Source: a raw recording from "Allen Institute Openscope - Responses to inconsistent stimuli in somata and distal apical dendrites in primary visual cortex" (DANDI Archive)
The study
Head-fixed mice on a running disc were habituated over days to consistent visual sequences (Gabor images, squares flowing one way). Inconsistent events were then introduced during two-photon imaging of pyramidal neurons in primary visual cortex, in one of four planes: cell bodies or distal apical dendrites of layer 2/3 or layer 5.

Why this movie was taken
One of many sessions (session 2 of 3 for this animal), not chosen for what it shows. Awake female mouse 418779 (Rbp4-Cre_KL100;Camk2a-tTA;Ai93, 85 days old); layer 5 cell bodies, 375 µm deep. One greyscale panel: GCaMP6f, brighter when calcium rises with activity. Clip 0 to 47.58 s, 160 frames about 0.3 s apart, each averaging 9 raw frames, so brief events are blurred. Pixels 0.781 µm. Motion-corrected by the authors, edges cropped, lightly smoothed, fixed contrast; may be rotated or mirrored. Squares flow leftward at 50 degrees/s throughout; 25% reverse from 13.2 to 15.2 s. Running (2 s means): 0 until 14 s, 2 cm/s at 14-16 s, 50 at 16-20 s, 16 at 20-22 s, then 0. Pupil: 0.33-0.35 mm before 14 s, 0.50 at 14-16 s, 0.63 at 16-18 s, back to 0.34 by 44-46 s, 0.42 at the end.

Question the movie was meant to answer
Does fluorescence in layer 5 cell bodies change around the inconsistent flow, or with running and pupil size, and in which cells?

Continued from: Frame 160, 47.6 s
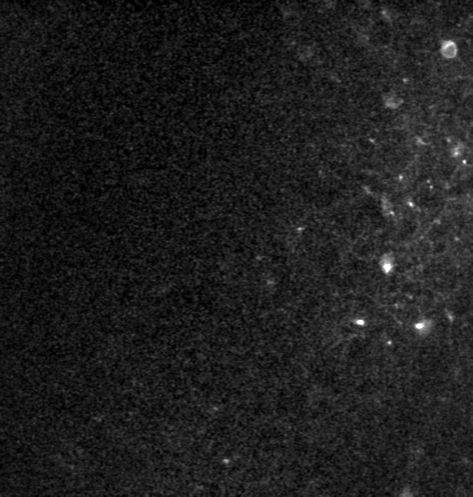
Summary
Layer 5 pyramidal neurons combine visual and feedback input and send cortical output; their spikes admit calcium, which GCaMP6f reports. Here they fire briefly and mostly separately, often seen best in dendrites probably filled by backpropagating spikes. At rest, spots and single somata flare from 3.9 s, and dendritic arbors at 10.8 and 11.1 s. One soma fires at 12.6-13.2 s, just before the reversal (13.2-15.2 s). Soon after reversal onset, at 13.5-13.8 s, a trunk, neurites and scattered dots light up. Broader bursts follow as the run starts (15.9 and 16.5 s) and at 18.3 s, then fade by 19.8 s while fast running continues. The soma above the upper bright cell fires at 18.3, 21.8, 23.6 and 27.8-28.4 s, then more weakly. At rest, arbors recur at 22.7-25.7, 31.1-32.6, 35.6-36.5, 37.7-39.5, 45.5 and 47.0-47.3 s, and the soma below the uppermost spot flares at 43.4 s. The tissue moves slightly at times (13.5, 20.3 and 46.7 s), but most strong changes rise fast, decay like GCaMP6f and keep their outline, so they are calcium.

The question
Partly. Activity is densest in the early run, averaging about 5 bright patches per frame at 15.5-20.1 s, against 0.5 before the reversal, 3.3 during it and about 1.5 after the run. It is carried mainly by trunk-like spots and dendrites whose somata are unidentified. The cluster 0.3-0.6 s after reversal onset is busier than any earlier moment, so a response is possible. Against it, the tissue moves in the same half second, some of the same dots flare together at 31.1 s without a reversal, and in three other sessions of this dataset, one from this mouse, reversal onset brought no rise. In those with the mouse still at the reversal, later bursts came mostly with pupil dilation or running. Arousal is thus the likelier driver. Among somata, the one above the upper bright cell is weak before 14 s and most active at 18-29 s, while the pupil is wide, but it continues at rest and one episode cannot prove the link. The somata active at 12.9 and 43.4 s follow neither variable. The ring-shaped soma does not brighten; it dims slightly while the pupil is wide, probably through movement. With one reversal followed closely by one run, this movie cannot separate stimulus from state or show adaptation.

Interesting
1. Separate structures light up together repeatedly: the uppermost spot with the straight neurite and long dendrite (10.8, 16.5, 22.7, 24.5, 25.7, 32.0 s); the fan-bearing trunk with dendrites beside the upper bright cell (11.1, 23.0, 24.2, 36.2, 47.3 s); and the trunk below the lower bright cell with the thicker dendrite (18.3, 35.6 s). Each set could be one neuron or cells sharing input. Recurrence, in and out of running, is sure; its cause is not. Volumetric imaging with single-cell tracing would test it.

2. The two brightest cells keep compact bright spots without visible transients. They could be silent, overloaded with indicator, unhealthy or autofluorescent, but the spots are saturated in every frame, so transients could be hidden. Spectral imaging, raw intensities, targeted recording and histology would help.

3. Trunks outlast thin branches (23.0-23.9 and 47.3-47.6 s), perhaps because thin branches clear calcium faster. I am moderately sure of the pattern, less of the cause, because noise hides thin branches first and clipping prolongs bright trunks. Faster imaging with a calcium-insensitive red fill would separate these.

